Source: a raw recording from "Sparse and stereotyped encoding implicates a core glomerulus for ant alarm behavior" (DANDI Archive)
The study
The authors image odour-evoked calcium signals in the antennal lobe, the brain's first smell centre, of living clonal raider ants (Ooceraea biroi). They ask how alarm pheromones are represented across glomeruli, and how alike this is between individuals.

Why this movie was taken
It is one of many recordings in which ants received alarm pheromones, general odorants or paraffin oil (negative control). Here a transgenic worker, 91-98 days into adulthood, from the unilateral alarm pheromone set received a general odorant, undiluted isopropanol, at 2.3-7.3 s. Olfactory sensory neuron axons express GCaMP6s, brighter when calcium rises. Right antennal lobe; up is lateral, right is anterior, though the picture may be rotated or mirrored. Two-photon; 40 volumes, about 1.2 s apart, 0-47.18 s. Each frame is a maximum projection of 8 of 33 planes (35-140 µm deep, 15 µm apart), so depths overlap. Left: fluorescence, dim planes brightened up to 5-fold. Right: largest dF/F against the first two volumes, black 0% or less to white +150%; falls are not shown, and movement or depth drift can cause speckle, patches or bright edges. Sideways shifts were cancelled per plane; bleaching was not corrected. 0.385 µm per pixel; no printed clock or scale bar.

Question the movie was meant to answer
Does fluorescence in the antennal lobe change around the isopropanol stimulus, and if so where, when and for how long?

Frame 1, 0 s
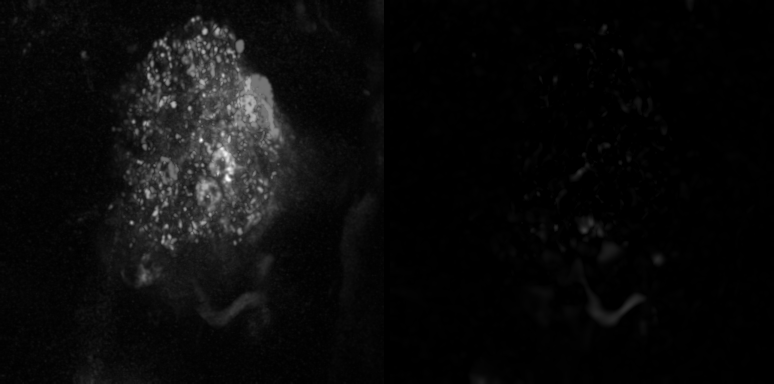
The ant's olfactory sensory neurons are at rest here, 2.3 s before isopropanol reaches the antenna, and this frame shows the anatomy of their axon endings. Their cell bodies sit in the antenna. Axons from neurons with the same odorant receptor typically converge on one glomerulus of the antennal lobe, where they contact projection neurons and local interneurons. Clonal raider ants have roughly 500 glomeruli, so an odour can be encoded by which few become active. When receptors depolarise these neurons, spikes open calcium channels in the terminals; calcium drives transmitter release and brightens GCaMP6s, so the signal reports input to the lobe rather than its output.

Resting GCaMP6s outlines a densely innervated lobe, with many bright puncta and several ring-like profiles, probably axon terminals gathered around glomerular rims. A smooth, bright patch on one edge could be a large glomerulus or an incoming axon bundle. The dF/F map is nearly dark, with faint patches in the medial lobe and along a curved strand beyond it. Because this volume helps define the baseline, those patches most likely reflect small differences between the first two volumes, from noise, movement or slight spontaneous activity. The experiment now asks which glomeruli, if any, isopropanol recruits, and for how long.

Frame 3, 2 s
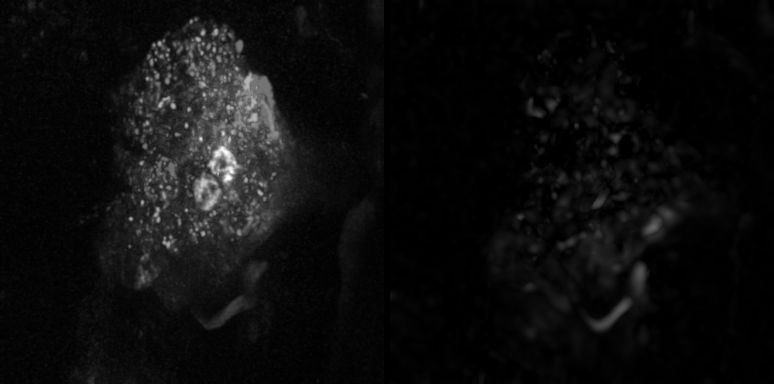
The sensory neurons show no clear isopropanol response yet. This volume falls at about the start of the stimulus, so odour may only just be reaching the antenna, and GCaMP6s takes time to brighten after calcium enters. The weak rises are scattered as fine speckle across the lobe, with brighter patches along its anteromedial edge, rather than filling whole glomeruli as input from one receptor type would be expected to.

Tissue movement explains this better. The curved strand beyond the medial lobe changes shape and position from volume to volume, supporting movement as the source of its earlier signal; it could be a trachea or other tissue that shifts as the ant moves. Within the lobe, two central ring-like profiles now stand out more sharply while another ring and some puncta fade, as a small depth shift would produce. The two rings show little coherent dF/F rise, so they are not yet convincing as activated glomeruli.

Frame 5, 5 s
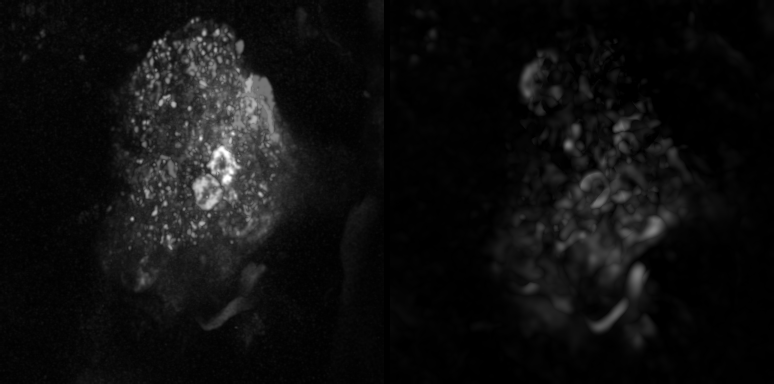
The sensory terminals may be starting to receive input over a broad area, about 2.5 s into the isopropanol stimulus. Since the last volume the lobe's fluorescence has risen by nearly a tenth, and the share of it with dF/F above 20% has grown from about an eighth to nearly a third. Weak calcium entry into many glomeruli would do this, but so would a change of depth. Individual sites are still uncertain. The posteromedial member of the central pair fills in and brightens, and dF/F rises along its rim. A curved rise also appears at the posterolateral edge of the lobe, with smaller, partly ringed patches between the two.

These local rises are modest and mostly form crescents rather than filled glomeruli, a shape that a small shift in depth also produces. Tissue is still moving: the strand beyond the medial lobe keeps changing shape, and the anteromedial edge patch brightened and then partly faded. So far no glomerulus shows strong activation. A true odour response should stay in the same glomeruli over the next volumes, then decline after the odour ends.

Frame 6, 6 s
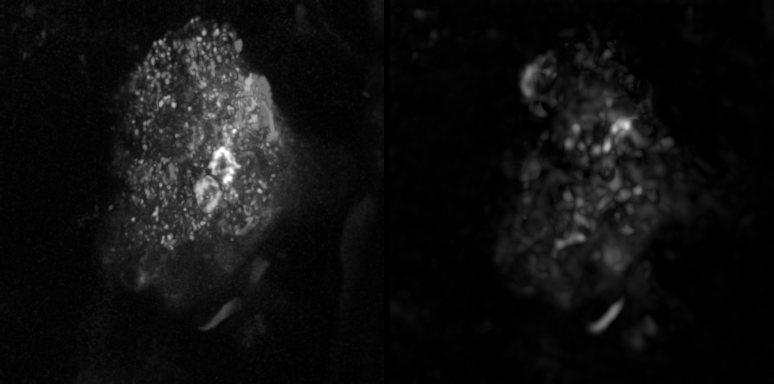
Late in the isopropanol stimulus, a small group of sensory terminals is now the best candidate for odour-driven input. Just lateral to the central pair of rings, a weak patch seen in the last volume has strengthened into a short arc of bright spots, the strongest dF/F rise inside the lobe so far. Two smaller spots posterior to it also persist. Growth in the same place while odour is present is what calcium entry into the axons of one or a few glomeruli would produce.

The previous candidate now looks weaker: the posteromedial ring has lost its dF/F crescent and its centre has dimmed, so that rise was more likely movement or a brief fluctuation. The anteromedial patch has also gone, while the posterolateral crescent remains, still shaped like a shifted edge. Because the tissue is still moving, the new arc could partly reflect depth drift. Around these sites a weaker rise keeps spreading: nearly half of the lobe now exceeds 20% dF/F, so any recruitment may be broad and shallow with one stronger focus, rather than confined to a few glomeruli.

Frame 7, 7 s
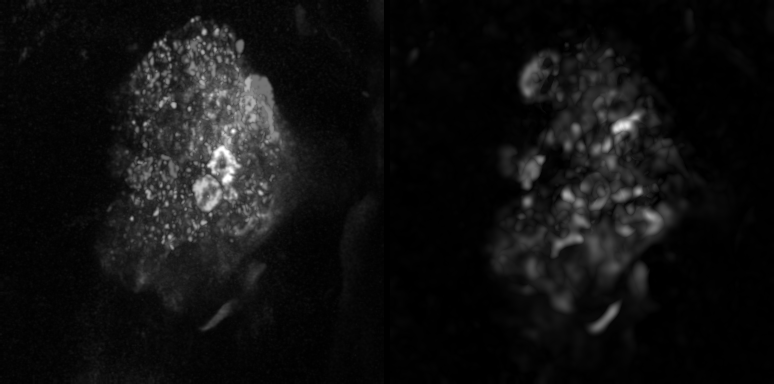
The sensory terminals lateral to the central rings still carry the strongest rise inside the lobe as the isopropanol pulse ends, so they remain the best candidate for odour-driven calcium entry. Their short arc has thickened in place into a band reaching toward the smooth anterior patch. The band overlaps the site of a glomerulus that 4-methyl-3-hexanol strongly activates in another recording of this ant, but here it stays a band at the medial side of that site and does not fill a round glomerulus.

A broader, weaker rise accompanies it: the lobe's fluorescence is now about a fifth above rest and some 60% of it exceeds 20% dF/F, while the smooth anterior patch has not brightened, so the illumination has not simply changed. Weak calcium entry into many terminals is possible. Other local rises are less specific. A patch at the posterior margin, a hook at the anteromedial edge and several medial spots strengthened together, and the posterolateral crescent became a fuller ring. Simultaneous changes along opposite margins suggest that depth drift contributes.

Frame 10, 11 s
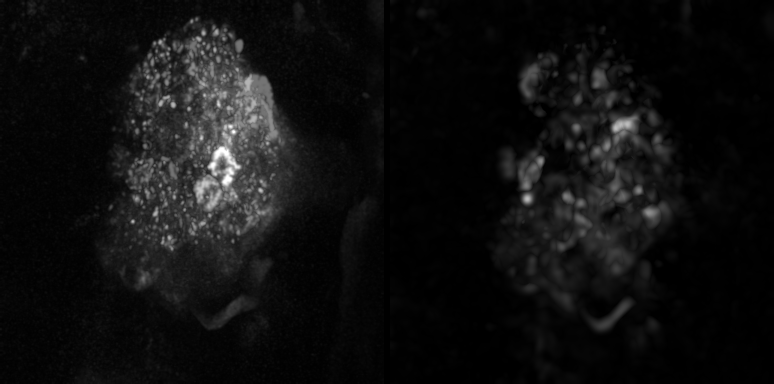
The sensory terminals still hold raised signal about 3.5 s after isopropanol ended, both in the anterolateral band and more weakly across the lobe. Mean dF/F in the band fell by about a third to 10 s, then partly recovered as the band broadened in place and its thin anterior tail shortened. Lingering odour, continued firing or slow calcium clearance, prolonged by GCaMP6s's own slow decay, could sustain it, but so could a lasting depth offset. The lobe-wide brightening has begun to ease only slightly, with about half of the lobe still above 20% dF/F. Its slow decline suits a weak, widespread response, although tissue movement is mixed in.

Other sites do not share one time course. A compact spot at the posterior margin, first visible late in the pulse, peaked at 10 s and has begun to dim, while the elongated patch beside it holds steady. The spot could be a late input or a structure drifting through view. The anteromedial hook stayed strong, then abruptly shrank to a small patch as the posteromedial ring dimmed and the strand outside the lobe became V-shaped. These joint changes favour tissue movement.

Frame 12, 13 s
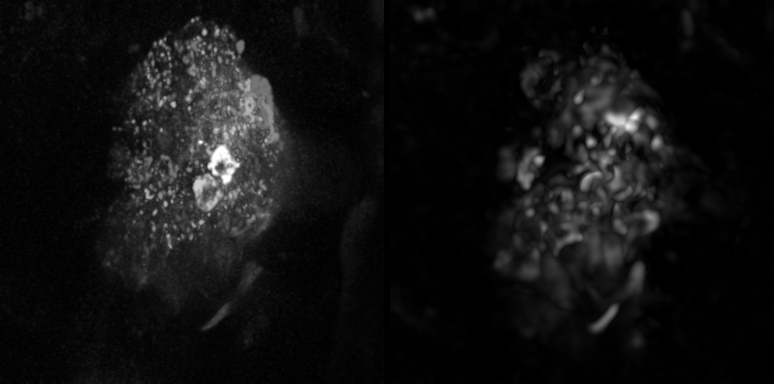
The sensory terminals of the anterolateral band have brightened again about 6 s after isopropanol ended, while the lobe has also shifted, so calcium and movement are both likely in the signal. Growth this late does not exclude an odour response: in another recording of this ant, a glomerulus at nearly the same site responded to 4-methyl-3-hexanol and stayed near its peak until about 16 s. That response reached some 270-290% dF/F and lit a whole round glomerulus, whereas the band averages about 65% and stays irregular. Lobe fluorescence is no higher than at 7 s even though dF/F has spread over about 70% of it, which suggests that displaced structures add to the map.

The surrounding tissue did change. Small crescents appeared across the central and medial lobe, one along the posteromedial ring as it filled in, and the anteromedial patch reopened into a hook. Small punctate profiles emerged within the smooth anterior patch, many lobe puncta faded, and the outer strand straightened. The compact posterior-margin spot broke up and faded, but the elongated patch next to it persists.

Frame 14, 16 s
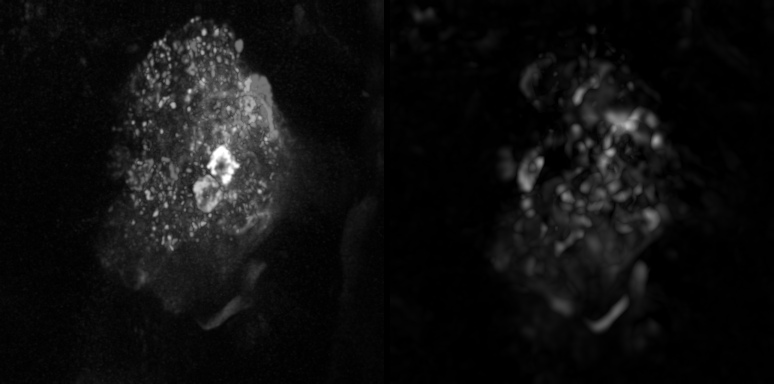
The sensory terminals in the anterolateral band have dimmed clearly, about 9 s after isopropanol ended. Mean dF/F in the band fell by about a fifth within one volume, leaving its spots in place. Falling calcium as firing stops could produce this, and a slow odour response could still be present this late, so timing does not settle it; nor does speed, since GCaMP6s can decay on that scale.

The surrounding tissue favours depth movement as at least part of the cause. The crescent on the posteromedial ring faded first and has now gone, and the diffuse rise around the band weakened along with it: the share of the lobe above 20% dF/F dropped from about 70% to 50% in the same volume, a faster fall than its fluorescence, which lost only a few per cent. Meanwhile a lateral spot lengthened into a streak, the smooth anterior patch lost some of its punctate detail and the outer strand bent again. At the posterior margin the elongated patch persists and has closed into a ring. Further smooth fading of the band would support calcium clearance; a rebound would point to movement.

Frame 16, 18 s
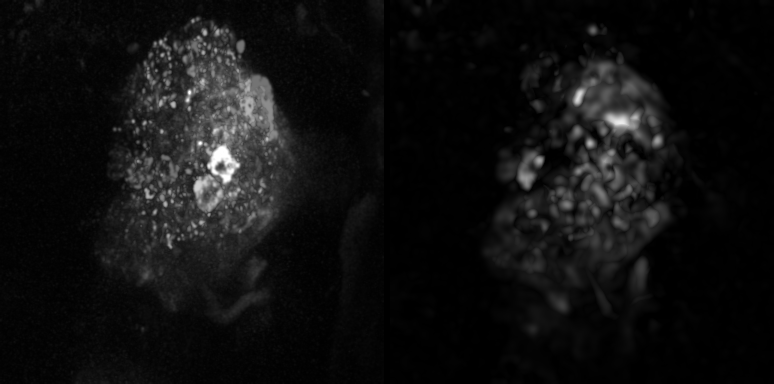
The anterolateral band has rebounded about 11 s after isopropanol ended, so its dip at 16 s was not the start of steady calcium clearance in the sensory terminals. The band regained brightness at 17 s, then tightened into a compact bar at 18 s. Renewed or spontaneous firing could do this, but no new odour was given, and the lobe's structure has returned closely to its arrangement at 13-15 s, when the band was last this bright. Movement is therefore probably a large part of the swing.

A faint, smooth rise has also spread through the anterolateral and medial lobe, crossing many glomeruli rather than filling a few. About 80% of the lobe now exceeds 20% dF/F, although its fluorescence rose only 2% in this volume. Weak, widespread calcium entry is possible, but the posterolateral crescent faded, the lateral streak shortened into a bright spot and the outer strand folded over the same interval, as a depth shift would predict. The strand changed only after the band had begun to recover, so it is an imperfect guide to movement inside the lobe. The posterior-margin ring, which appeared as the pulse was ending, persists.

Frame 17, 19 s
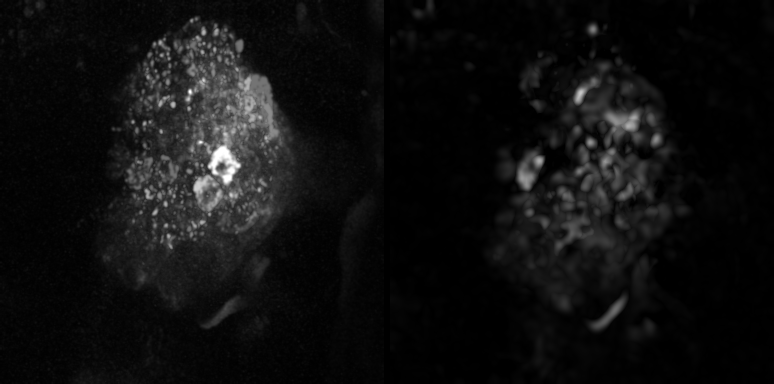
The lobe appears to have moved back toward the depth it held at 16 s, and the sensory terminals show no new odour-linked event about 12 s after isopropanol ended. Within one volume the anterolateral band lost its bright core and split into a dimmer posterior part and a brighter anterior knot, while the smooth rise across the anterolateral lobe weakened by roughly a third without disappearing. As at 16 s, the lateral spot lengthened into a streak as the band weakened; at 18 s both changes had run the other way. That repeated coupling is easier to explain by tissue rocking through the imaged planes than by separate bursts of firing.

The outer strand has also changed from a fold to a single straight rod, and a faint branched patch has appeared in the medial lobe. Brief, weak calcium entry could still have contributed to the smooth rise, since GCaMP6s can dim this fast. The posterior-margin ring persists through these swings, so it probably reflects a lasting offset or slow local change.

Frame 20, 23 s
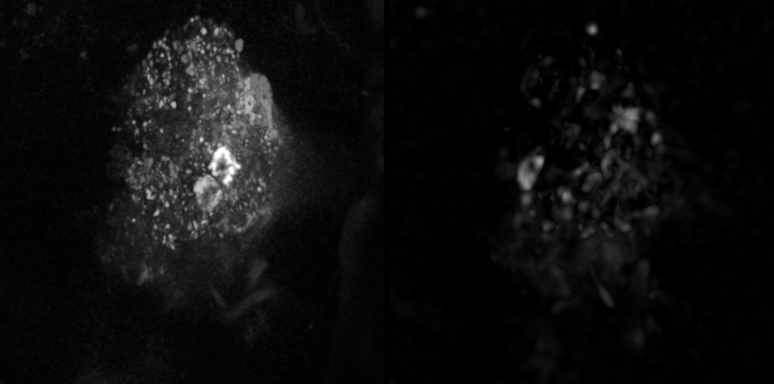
The lobe's widespread weak rises collapsed together about 16 s after isopropanol ended, most likely because tissue moved back toward its baseline depth: its structure now resembles the first volumes more closely than at any time since the pulse. From 19 to 22 s the main sites were fairly steady: the anterolateral band stayed bright, the branched medial patch persisted and the smooth anterolateral rise lingered, weakening at its edges. Then, within one volume, the smooth rise and branched patch nearly vanished, the lateral streak, already weakening, faded further, and the band shrank to a dimmer, compact patch at its anterior end.

The outer strand split from a rod into a V in that same volume, supporting movement, although it had lengthened at 21 s with little change in the lobe. Beneath this step, lobe fluorescence has been sinking slowly since about 15 s, as fading calcium would allow. The posterior-margin ring barely changed, and a small spot at the lateral tip of the lobe, which appeared around 15-19 s, stays bright. The drop is therefore not uniform; lasting local displacement or sustained local calcium could maintain these two sites.

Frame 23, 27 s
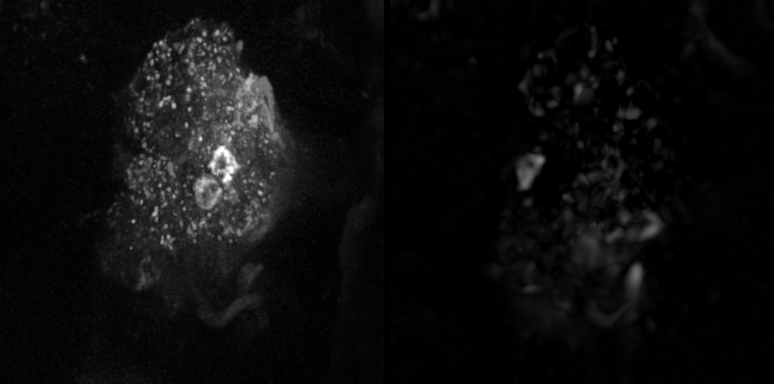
The lobe has rocked through the imaged planes again, about 17-20 s after isopropanol ended, but its overall brightness has also fallen back to rest. In the 25 s volume, the anterolateral patch brightened, a one-sided crescent appeared on the posteromedial ring, the anteromedial hook strengthened and a diffuse rise spread over the medial tissue. By 27 s the crescent had nearly gone, the other rises had weakened and the anterolateral patch had dimmed to fragments. The crescent and hook also strengthened together at 13 s, and this repeat favours displacement over separate bursts of firing. The outer strand changed shape from volume to volume.

At 27 s the lobe's structure resembles both its state at 2-4 s and at 8 s. Its fluorescence matches the former but is about 14% below the latter. Movement alone does not easily explain that difference, so some of the broad brightening during and after the odour was probably weak calcium entry that has since cleared. The posterior-margin rise stayed strong throughout, and its hollow centre largely filled in. It began as the pulse was ending but has not declined with the rest, so sustained local calcium or a lasting offset remains more likely than a simple response.

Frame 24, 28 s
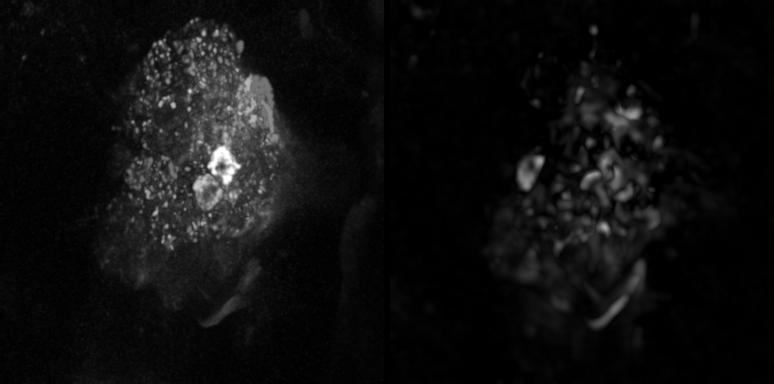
The lobe has probably shifted abruptly, about 21 s after isopropanol ended, rather than its sensory neurons firing in response to odour. Within one volume, crescents of raised dF/F appeared along both central rings and among the puncta around them, while the anterolateral band rebounded as a curved patch. The anterolateral ring's terminals brightened and its centre partly filled in. Lobe fluorescence rose by about 9% and the share above 20% dF/F from under a tenth to about 40%, with no new odour. Spontaneous calcium entry is possible, but narrow crescents on many neighbouring structures at once fit displaced edges better, so a fairly broad rise can appear here without stimulation.

Other tissue changed in the same volume: a small ring in the posteromedial lobe disappeared, the smooth anterior patch changed in outline and the outer strand went from a curve to straight rods. The anteromedial hook weakened while the crescents strengthened, so a single displacement does not couple the two; the tissue probably deforms in several ways. The posterior-margin rise stays bright, though part of its centre has hollowed again.

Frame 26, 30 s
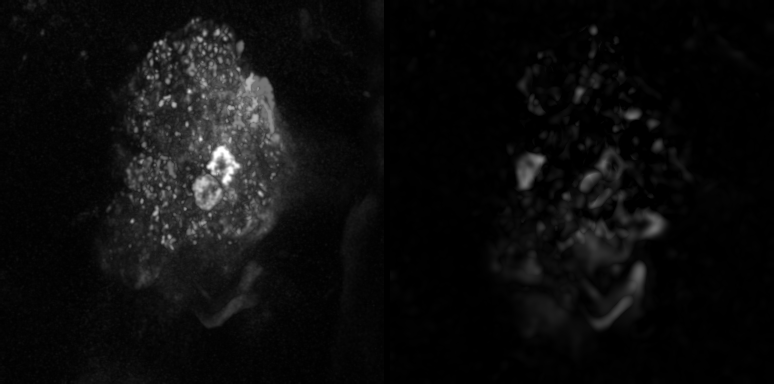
The sensory terminals still show no coordinated firing about 22 s after isopropanol ended; the lobe is most likely still deforming. The crescents on the central rings and neighbouring puncta broke into weak fragments at 29 s, while the anterolateral patch kept its bright core. At 30 s the opposite happened: that patch shrank to a small spot, the posteromedial ring filled in and regained an edge rise plus a thin second line, and the anteromedial hook returned strongly.

Separate bursts of calcium entry could in principle alternate like this, but edge-shaped rises that come and go within one volume fit displaced tissue better. The outer strand also went from nearly straight to a thick bend as the hook returned. Hook and crescent rise together again, though 28 s showed that the link is loose. The posterior-margin rise persists, changing from rounded to wedge-shaped; sustained calcium or a lasting offset remains possible there.

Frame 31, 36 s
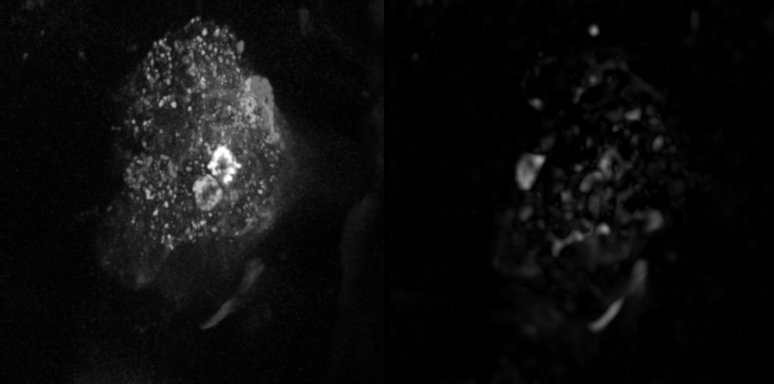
The lobe is most likely alternating between a few tissue positions, and its sensory axons show no new odour-linked response up to about 29 s after isopropanol ended. At 31-33 s the anteromedial hook and the posteromedial ring's crescent collapsed, a branched patch appeared in the medial lobe and the outer strand straightened into a rod. At 34 s all of this reversed, and now the branched patch and rod have returned together, as at 19 s, although some hook and crescent remain. Glomeruli firing separately would have little reason to follow the shape of tissue outside the lobe, so this repeat strengthens the movement reading. The mixed pattern now again suggests more than one kind of deformation.

The posterior-margin rise kept its place and strength throughout, so this rocking alone does not explain it. A lasting local offset or sustained calcium in nearby terminals remains possible. It began around the end of the pulse, but its failure to decline nearly 30 s later ties it poorly to a brief odour.

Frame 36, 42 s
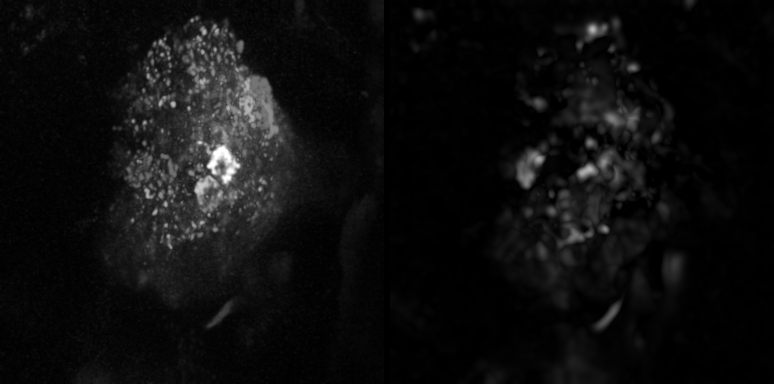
The lobe has most likely been displaced again, into an arrangement close to the one it held at 22 s, and its sensory axons still show no odour-locked response about 35 s after isopropanol ended. The rises first waned at 38-39 s, when the posteromedial ring's crescent, then the anteromedial hook, nearly vanished. Both returned together at 40 s, and by 41 s diffuse signal had spread through the anterolateral lobe, with the band there rebounding.

At 42 s the hook disappeared, the crescent contracted to a compact bright patch like the one at 22 s, and the posteromedial ring lost its rounded outline. The small spot at the lobe's lateral tip strengthened, and a rise appeared outside the lobe beside the shortened outer strand, where calcium in these glomeruli cannot explain it. That outside patch is the new feature. Late spontaneous firing could add to the band or compact patch, but the changed anatomy makes their dF/F unreliable. The posterior-margin rise persists with only a more irregular shape, so its cause remains unresolved.

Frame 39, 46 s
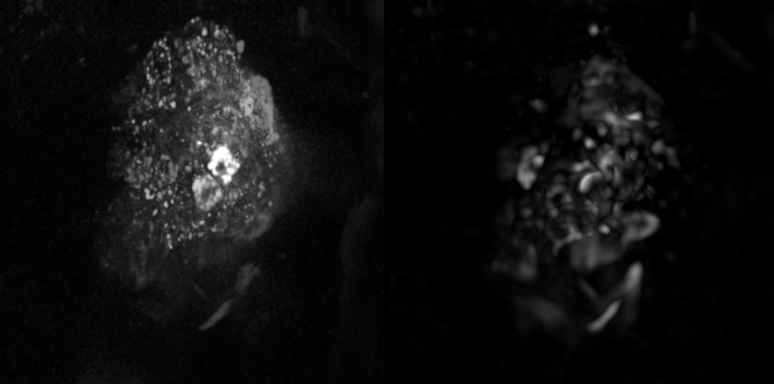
The lobe has probably swung back from its 42 s displacement towards a position seen before, and its sensory axons show no odour-locked calcium response about 39 s after isopropanol ended. The anteromedial hook returned first, at 44 s, then grew into a broad loop. The posteromedial ring's compact patch gave way at 45 s to a sharp one-sided crescent as the ring regained its rounded outline. A broad medial rise followed, while the strand outside the lobe extended and branched. That staggered sequence suggests continuing deformation, although firing in some terminals could add to it.

About half of the lobe exceeded 20% dF/F at 44-46 s, close to the extent reached during the odour, so the spread of dF/F alone cannot identify a response. Lobe fluorescence, however, stayed lower than at 7-13 s. The anterolateral site now carries a bright anterior knot, but its many rebounds without stimulus leave its early rise unproven as an odour response. The posterior-margin rise persists almost unchanged, from local calcium or a lasting offset. Any isopropanol input was weak and mixed with movement; this recording cannot rule it out.

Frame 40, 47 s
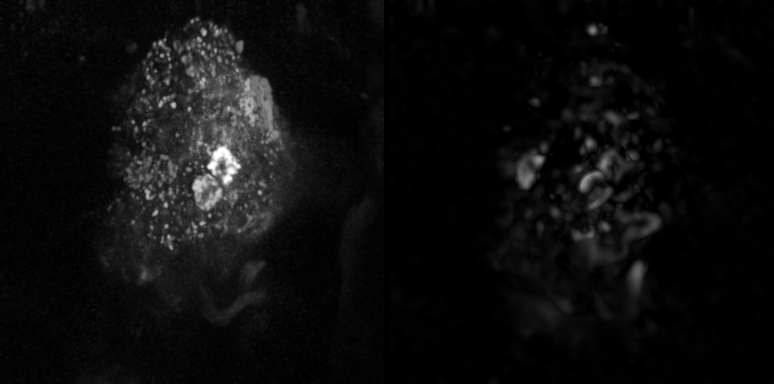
The lobe is probably still deforming as the recording ends, about 40 s after isopropanol stopped, and its sensory axons show no late rise that can be tied to the odour. Within one volume the anterolateral site lost its bright anterior knot and the broad medial rise weakened, as the strand outside the lobe lost its branched shape. The posteromedial ring kept its crescent and gained a thin line along its opposite edge, much as at 30 s. Paired edges around a dimmer centre suggest a changed cross-section of the glomerulus, although calcium in its rim terminals could contribute.

The posterior-margin rise dimmed only slightly. Having appeared as the pulse ended and outlasted every swing, it fits a lasting offset or slow local calcium better than a simple response to odour. Across the movie, the two best signs of isopropanol input are the early band of anterolateral terminals and the weak, lobe-wide brightening that swelled during the pulse and faded by about 27 s. Repeated rebounds without odour leave both unproven. A steadier preparation or repeated trials would be needed to tell weak input from movement.

